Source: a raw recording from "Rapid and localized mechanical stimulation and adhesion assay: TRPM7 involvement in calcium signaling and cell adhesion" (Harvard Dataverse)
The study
The authors vibrate a glass probe on a soft gel beside human umbilical vein endothelial cells (HUVECs) and record calcium. One series varies the gel coating to alter adhesion; another compares TRPM7 siRNA with non-targeting siRNA.

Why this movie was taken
It is one of many single-field recordings collected to compare conditions, and was not selected for what it shows. The gel (about 20 kPa polyacrylamide, 37 C) had no crosslinker or fibronectin; no siRNA, according to the file name. Left: DIC. Right: same field, YPet/ECFP ratio of the Cameleon FRET sensor (higher = more calcium), log scale: blue <=1.5, cyan 2.0, green 2.7, yellow 3.7, red >=5. Brightness follows sensor fluorescence; colour in dim areas is unreliable. 40x widefield, pixel about 0.4 um (inferred). 38 unevenly spaced frames over 608 s: frames 1-5 at 0-120 s, every 30 s; frame 6 at 230 s; then about every 10 s to 518 s, and every 30 s to 608 s. The stimulus (about 207 Hz, probe about 6 um from the cell edge, then lifted) fell in the unfilmed gap between frames 5 and 6; probe position is not logged. Fluorescence was smoothed and background-subtracted, without bleach or drift correction.

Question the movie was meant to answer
Does the calcium ratio in this cell differ before and after the stimulus, and if so when and where?

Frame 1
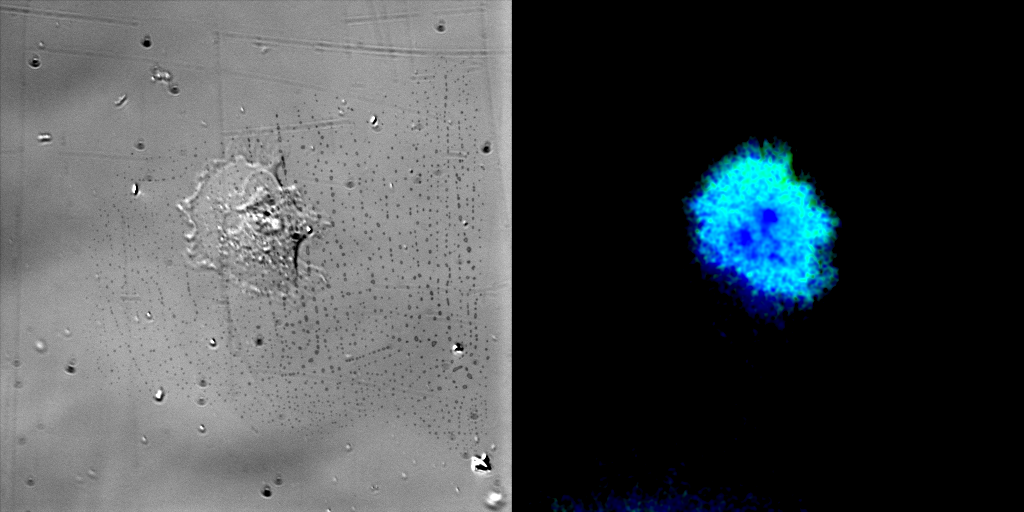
This is a single human umbilical vein endothelial cell, a type that lines vessels and converts mechanical force into calcium signals. Endothelial cells generally hold cytosolic calcium near 100 nM by pumping it out across the plasma membrane and into the ER. Force carried through integrins, the actin cortex and membrane can open channels (TRPM7 is the study's candidate), and IP3 receptors can add calcium from the ER. Cameleon reports this because calcium-bound calmodulin folds onto its partner peptide, bringing ECFP and YPet closer and raising FRET. The experiment asks whether vibrating the gel beside the cell triggers such a signal when the gel carries no crosslinker or fibronectin, so integrins should have little specific ligand to grip.

The cell is attached but only modestly spread: it has a compact outline, a scalloped, ruffle-like margin on one side, folded edges on the other and a thick granular centre. Its calcium looks low and fairly even, with a ratio near 2 across most of the cytoplasm and no local hot spot. Two central patches sit near 1.5; they are probably organelle-rich or autofluorescent regions rather than true calcium lows. The lower ratio along one dim edge is unreliable. One frame cannot show whether this baseline is steady.

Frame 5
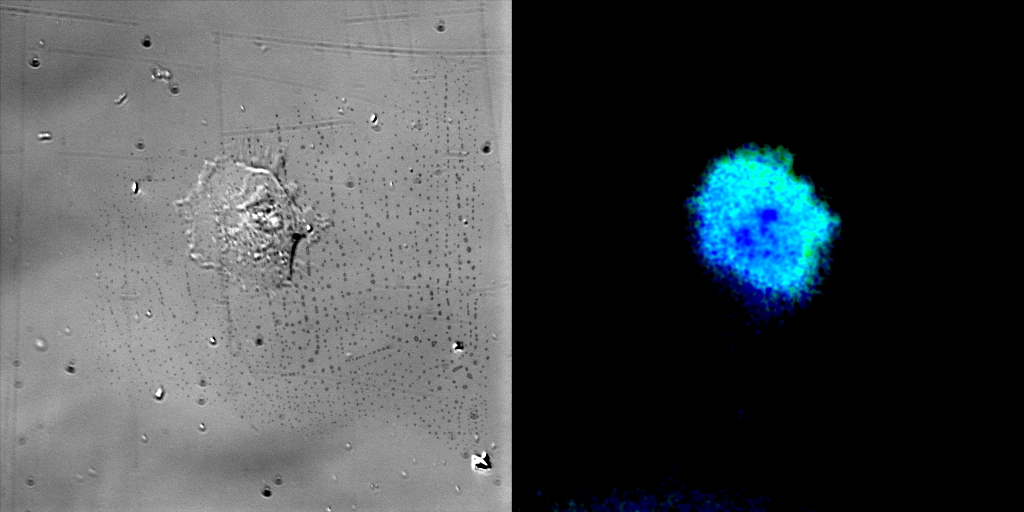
The cell holds its resting calcium low while its actin-rich edge keeps remodelling. By the acquisition schedule this is frame 5, about 120 s, so it closes the pre-stimulus baseline. Cytoplasm outside the two central patches stays at a ratio of about 1.9, varying by only about 1% over the five frames, with no spike, wave or downward drift, as expected if pumps balance leak and bleaching is slight. A small fleck of about 2.3 at the folded margin appears in the last frame only; like the flecks at the thin margin, it lies on a moving edge and is weak evidence for local entry. The central patches stay in place, supporting fixed structures rather than transient calcium lows.

Meanwhile the cell changes shape: a thick ruffle builds along its upper margin, the scalloped side margin reshapes, and the lobe beside the folded edge withdraws, so the spread area already shrinks by a few per cent. Branched actin probably drives the ruffles, and weak anchorage on ligand-poor gel may let protrusions fold back, though attached cells ruffle too. This motility occurs without a visible global calcium rise.

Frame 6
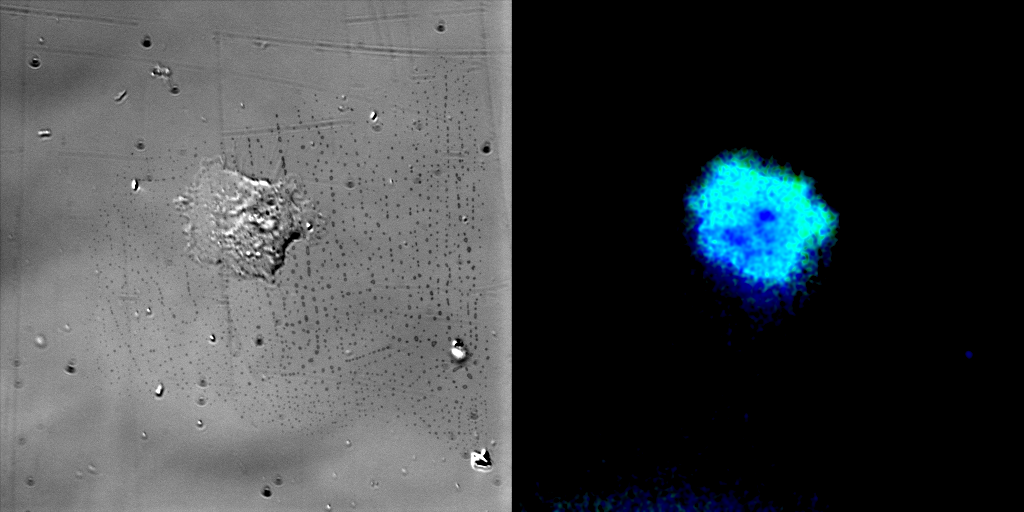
By the acquisition schedule this is frame 6, about 230 s, the first view after the unfilmed vibration, and the cell shows at most a marginal calcium increase. Cytoplasm outside the central patches reads about 1.94 against 1.91 before, under 2%, with no global surge or spreading wave. The larger change is inside the two patches, where the ratio rises from about 1.6 to 1.7; patches that move, or that get covered as the cell bunches up, explain this better than calcium release. A brief rise could have come and been cleared within the 110 s gap. Other cells in this dataset still showed their response when imaging resumed, one on uncoated gel as a rise over the whole cell that was gone about 25 s later, so a response here would have had to be earlier or shorter.

The cell's shape changes more clearly: its body bunches into a coarse, ridged mass, the large ruffle has collapsed and the edge below the fold has pulled in, while the scalloped side stays flat. Its area is about a tenth smaller than at 120 s, after a few per cent of loss during the baseline. Actomyosin contraction on weak anchorage probably drives this, but the gap cannot separate a response to the probe from contraction already under way.

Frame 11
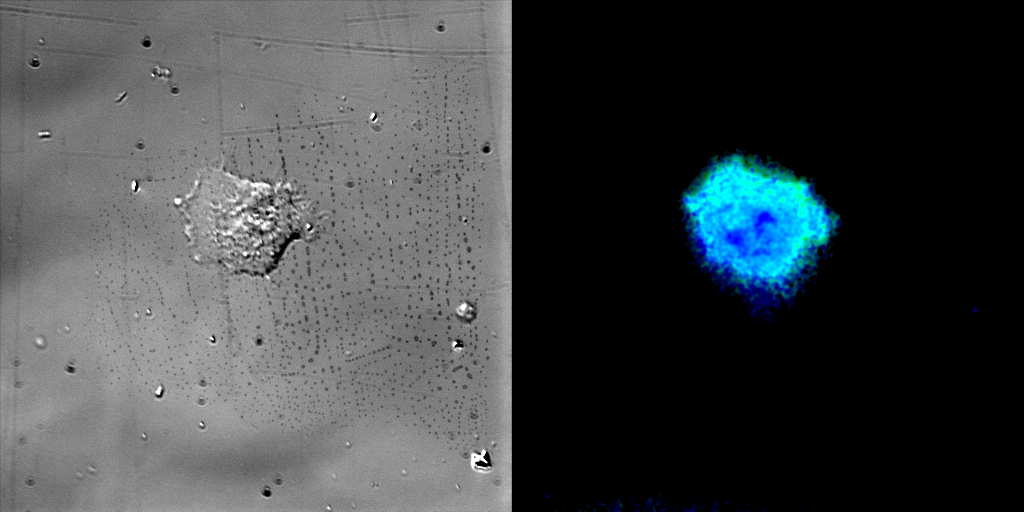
By the acquisition schedule this is about 280 s, and the cell is holding calcium low after the stimulus, with no new spike or wave in frames about 10 s apart. The cytoplasm varies by about 2% without a trend: it reads highest at 268 s and drops back to its pre-stimulus value in the last frame, where the two central patches also stand out again. That is the size of frame-to-frame scatter, not the tail of a rise being cleared, so the slight increase noted earlier remains unproven. Higher-ratio flecks by the pointed lobe and lower edge are small and short-lived, so they are weak evidence for local entry.

The cell's edge is more active than its calcium. A smooth round bump, probably the first bleb, bulges from the lower margin at 248 s, is still full at 258 s and is nearly resorbed by 268 s, as pressure lifts membrane off the cortex and actin and myosin then pull it back. The ratio over it dips to about 1.5 as it appears and reaches about 2.1 as it shrinks, which movement between the two sensor exposures would produce. The flat, scalloped side draws in and folds into a thicker rim with a pointed, knobbed corner, probably as actomyosin pulls in weakly anchored lamella; the coarse ridges over the body persist.

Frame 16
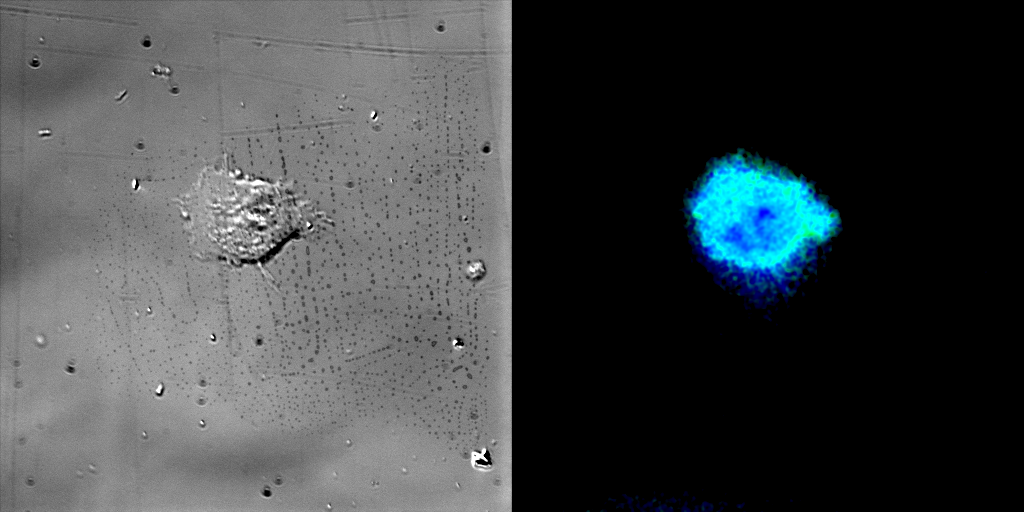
By the acquisition schedule this is about 330 s, and the cell still keeps its calcium low while it contracts. Cytoplasm outside the central patches stays at about 1.92–1.93, without trend, and the patch farther from the pointed lobe fades. Because the ratio does not fall over successive exposures, bleaching has little effect, and organelle movement or changing cell thickness explains the fading patch better than calcium release, since no wave or hot spot spreads.

A smooth, round bump swells from the scalloped side just beside the pointed corner, appearing at 298 s, largest at about 5 µm across at 308 s, then shrinking over the next 20 s. Cytoplasmic sensor fills it, so it is probably a bleb: pressure lifts membrane off the cortex until new actin and myosin pull it back. The ratio is low over it as it appears, about 1.7, and rises to about 2.1 as it shrinks. Such a reversal is what edge movement between sensor exposures would give, so it is weak evidence for calcium entry. Small knobs also form on the upper margin. The lower margin pulls in and leaves thin strands, probably retraction fibres, showing that some adhesions hold even on this ligand-poor gel.

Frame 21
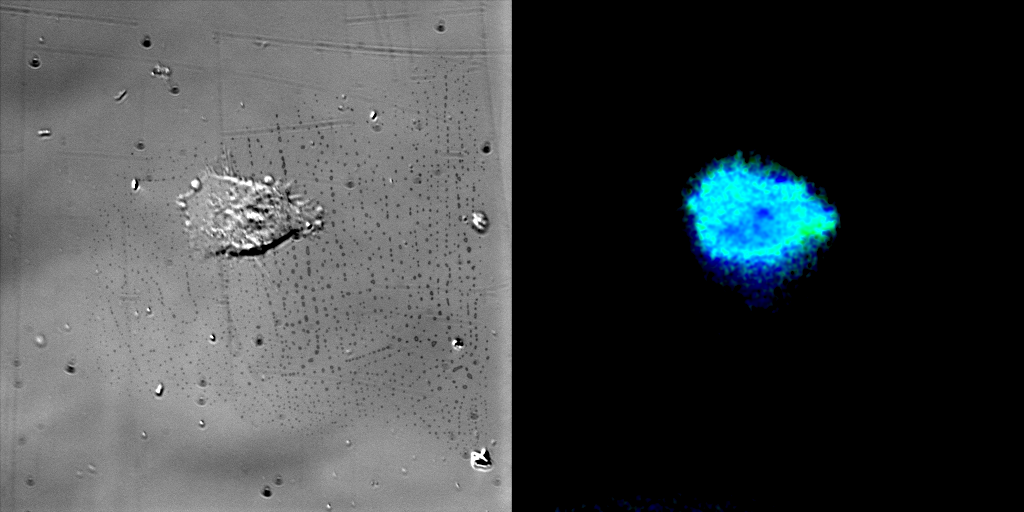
By the acquisition schedule this is about 380 s, and the cell keeps contracting and begins to bleb at several places while its overall calcium stays low. Most of the cytoplasm remains near a ratio of 1.9, and no wave crosses it. The base of the pointed lobe reads about 2.1 through most of the interval and jumps to about 2.3 in the last frame only. Local channel entry could do this, but the rise stays confined to a thin, moving edge, and in the same frame the ratio falls to about 1.6 over a bleb that has just appeared on the upper margin. Edge movement between the two sensor exposures is at least as likely.

A small round bump forms on the scalloped side midway through, and by the end others stand there and on the upper margin. They are probably blebs, with contractile pressure lifting membrane from weak spots in the cortex. The lower margin straightens and its retraction fibres thin and fade, which may mean that some adhesions there are letting go, while a fringe of fine strands is drawn out from the upper margin. The lobe thickens, giving the cell a wedge shape.

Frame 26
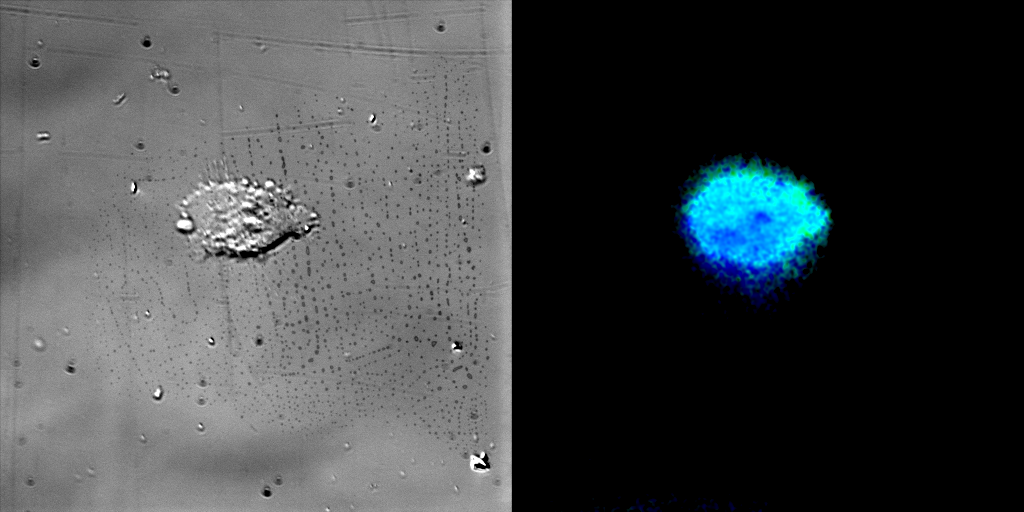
By the acquisition schedule this is about 430 s, and the cell goes from scattered blebbing to blebbing around much of its edge, still without a calcium surge. Small round bumps multiply into a row along the upper margin and then roughen the lower one, while those on the scalloped side come and go, leaving one larger bleb, about 6–7 µm across, at the end. Actomyosin tension is probably raising pressure under a cortex that detaches easily. The upper margin also draws in and its fringe of probable retraction fibres becomes more exposed, and the cell rounds into an almond shape, so some anchorage remains there.

The high ratio at the base of the pointed lobe falls from 2.3 to 2.1 within one frame and then only flickers, which favours edge movement over sustained calcium entry. On the scalloped side the ratio again starts low over new blebs and recovers within 10–20 s. The rest of the cytoplasm stays level at about 1.92, and the two central patches persist, though fainter than before the stimulus. At this sampling, the blebbing shows no matching global calcium rise.

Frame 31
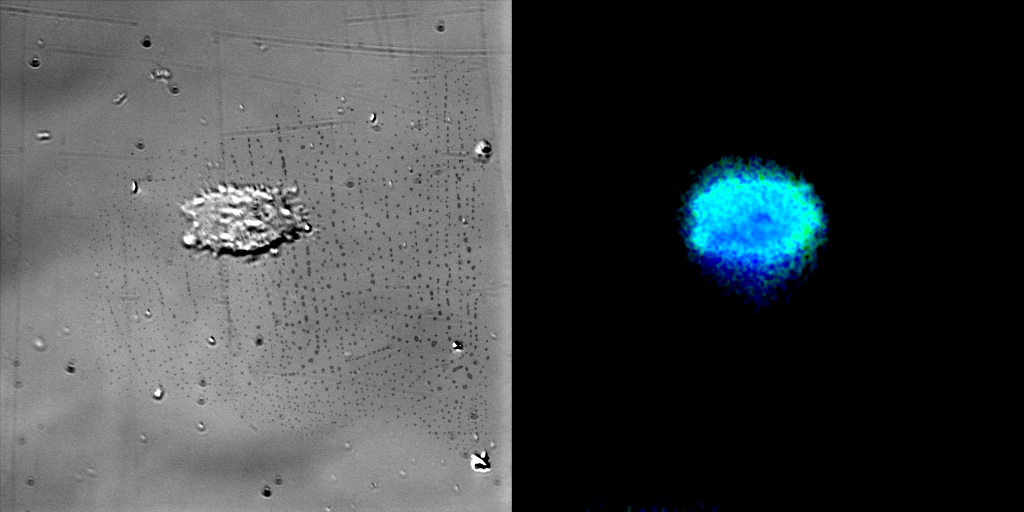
By the acquisition schedule this is about 480 s, and the cell keeps cycling blebs and rounding up while its overall calcium stays low. On the scalloped side the large bleb shrinks, a cluster swells at the upper corner and is resorbed, and another rises at the lower corner and is already smaller by the end. Each lasts a few tens of seconds, probably because pressure escapes at one weak spot in the cortex until actin and myosin rebuild there.

The ratio dips locally as each of the two later blebs appears, then rises about 10–20 s later as it settles or shrinks. That paired reversal fits edge movement between the sensor exposures better than calcium entry. The rest of the cytoplasm holds near 2, with the interior slightly lower and no wave.

The pointed lobe draws in and blunts, the upper margin becomes knobby and its retraction fibres grow hard to see, so anchorage there is probably weakening.

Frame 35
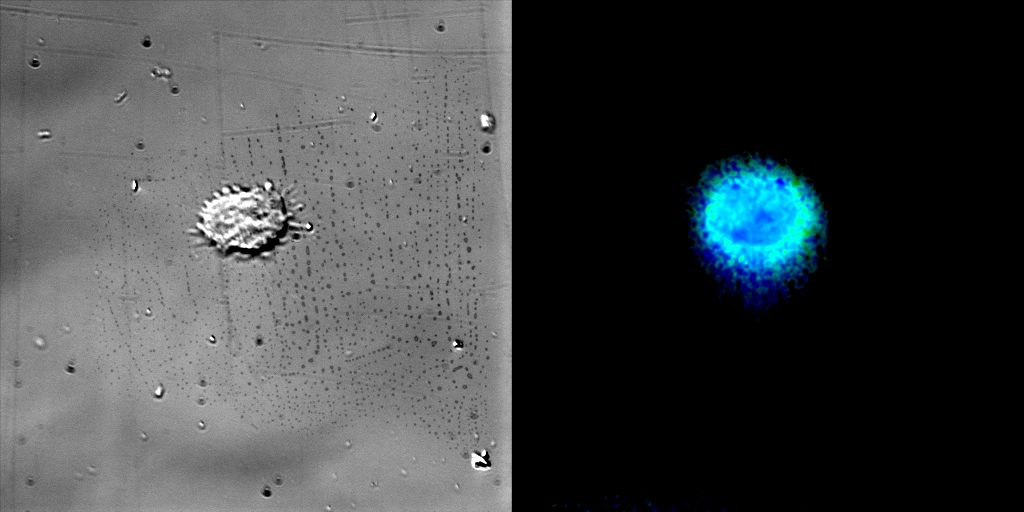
By the acquisition schedule this is about 518 s, and the cell rounds up quickly, still without a global calcium rise. The bleb at the lower corner of the scalloped side is resorbed first. That side then draws inward and becomes fringed with short radial spikes, while the body behind the pointed lobe pulls back, leaving a strand that ends on a small refractile particle present there since the first frame. The almond becomes a compact oval. Actomyosin contraction is probably outpacing weak adhesion; the spikes and strand look like retraction fibres, so scattered attachments still hold. Small knobs, probably blebs or short microvillus-like folds, persist on the upper margin.

The interior stays just below a ratio of 2, and both central patches remain, though faint. As the lobe retracts at 488 s its base flickers to about 2.3–2.4 for one frame. A slightly higher rim then develops around much of the body, about 1.96 against 1.85 inside, clearest about 10 s before the end and already fainter along the lower side. Submembrane calcium entry is possible, but an edge shrinking inward between sensor exposures, or out-of-focus light from a thicker cell, explains both more simply.

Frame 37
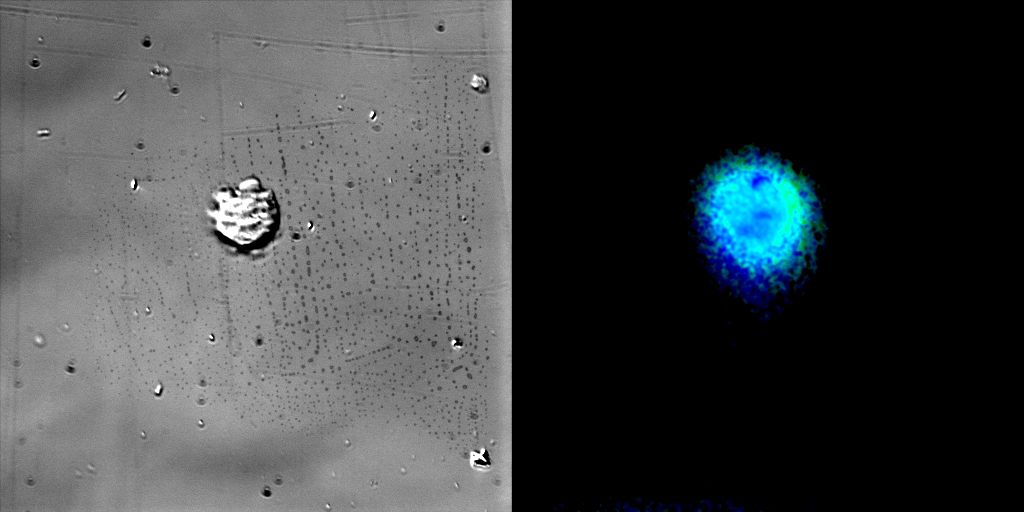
By the acquisition schedule this is about 578 s, and the cell goes from a spiky oval to a nearly round body about 27 µm across, less than half its first width of about 60 µm, with no global calcium rise. The spikes on the scalloped side are lost first. Those on the pointed-lobe side last about 30 s longer and then disappear, and the strand lets go of the refractile particle, which stays behind on the gel. Cortical actomyosin tension has probably overcome most of the visible attachments, as expected where integrins have little ligand, though the cell may still be held underneath.

Small knobs on the upper margin give way to one larger rounded bulge, probably a bleb. The ratio dips exactly there, to about 1.7, repeating the pattern seen as earlier blebs appeared and again suggesting movement between exposures.

The higher-ratio rim is at its strongest at 548 s, about 2.0 against 1.86 inside, while the body is drawing in, and by 578 s it fades except on the pointed-lobe side, which retracted last. That favours edge motion over sustained submembrane entry, while the interior stays just below 2. The fuzzy low halo is dim, out-of-focus light from a taller cell.

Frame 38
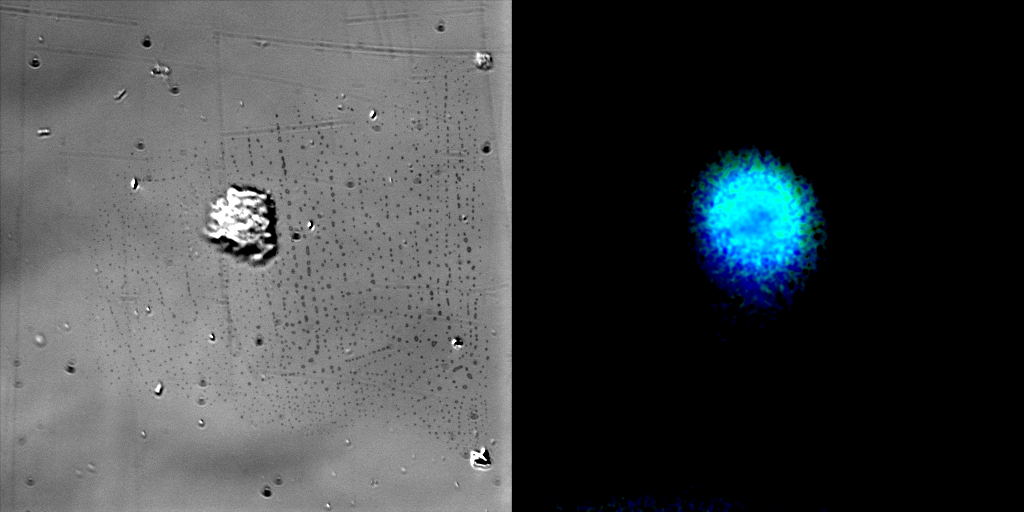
The rounded cell keeps reshaping its cortex rather than settling as a sphere. In this last frame, at 608 s, the rounded bulge on the upper margin has gone, leaving a flattened top, while the body has become angular and its coarse ridges have broken into finer granules. Actin and myosin have probably pulled the bleb back in and contracted the cortex unevenly, or the body has tilted on its remaining attachments.

The ratio dip over the bulge disappears with it, which fits a moving bleb better than a local calcium change. The interior rises slightly, to about 1.96, and its low patches shrink to one faint area. This is within about 2% of earlier readings and probably reflects shifting organelles or cell thickness.

Overall, calcium shows no clear sustained difference before and after the stimulus: outside the central patches the cytoplasm averages about 1% higher afterwards, no more than its frame-to-frame scatter. The patches themselves fade from about 1.6 to nearly 1.9 as the cell heaps up, which raises the whole-cell reading slightly. A transient inside the unfilmed 110 s cannot be excluded, nor can one recording tie the rounding to the probe.

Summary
Endothelial cells normally keep cytosolic calcium low by balancing leak against pumps, and cortical actomyosin sets their shape against adhesion to the substrate. Times here follow the acquisition schedule. From 0 to 120 s this HUVEC held a ratio near 1.9 while its edge ruffled and its spread area shrank by a few per cent. By 230 s, after the unfilmed stimulus, its body had bunched up, the large ruffle had collapsed and the area was about a tenth smaller, with a ratio increase under 2% in the cytoplasm outside its central patches. It then drew in its margins, pulling out thin strands that were probably retraction fibres. Round bumps, probably blebs, appeared from 248 s, first singly, and spread around much of the edge by 430 s. The cell went from wedge to almond to a spiky oval at 518 s, lost its spikes by 578 s, and was compact but angular at 608 s, less than half its first width. Contraction probably outpaced weak adhesion on this ligand-poor gel. Calcium stayed low throughout, with only small edge flecks.

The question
The movie answers this partly. Calcium shows no clear sustained difference: outside two low central patches the cytoplasm averages 1.91 in frames 1–5 (0–120 s) and about 1.92 from frame 6 (230 s) to frame 38 (608 s), without a wave or global surge. The whole-cell average rises by about 2%, mostly because the patches fade as the cell thickens. The clearest local rises, about 2.3 near the base of the pointed lobe at 378 s (frame 21) and up to 2.4 at 488 s (frame 32), and the rim at 508–548 s, lie on moving edges; a 2.3 fleck stood on the folded margin before the stimulus too (frame 5). In earlier work with a similar probe on crosslinked, fibronectin-coated gel, 80% of HUVECs responded globally and the rest locally (PMC3203865). In this dataset some cells on uncoated gel did respond: one rose over the whole cell by about 9% and another to about 3 locally, fading within about 25–35 s of imaging resuming. A response inside the 110 s gap here could still have been missed. Without an unstimulated control, neither calcium nor rounding can be tied to the probe, and contraction had begun before it.

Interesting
1. The cell blebs and rounds without a visible calcium surge. RhoA–ROCK may drive myosin at resting calcium; in human vascular endothelial cells a microtubule-depolymerizing drug causes blebbing, with a Rho–ROCK–myosin light chain pathway involved (PMC7339229). The observation is fairly secure; the mechanism here is a guess. Compare unstimulated cells, ROCK inhibition and calcium chelation, with faster imaging through the stimulus.

2. The ratio dips, to 1.5–1.8, as several blebs appear and reaches 2.0–2.1 within 10–20 s as they settle or shrink. This is the reverse of the calcium rise reported in expanding blebs of DLD1 cells (PMC7817837). Movement between exposures is likeliest, and it could hide a real bleb signal. Confidence is moderate. Record both emissions simultaneously and repeat with a calcium-insensitive FRET construct.

3. Fibre-like strands persist on a gel without added ligand, so some anchorage exists, perhaps through adsorbed serum proteins or matrix the cell secreted. The anchorage is likely; its source is unknown. The last strand ended on a refractile particle that was there from 0 s, perhaps debris that served as an anchor point. Stain fibronectin and paxillin, and block integrins.

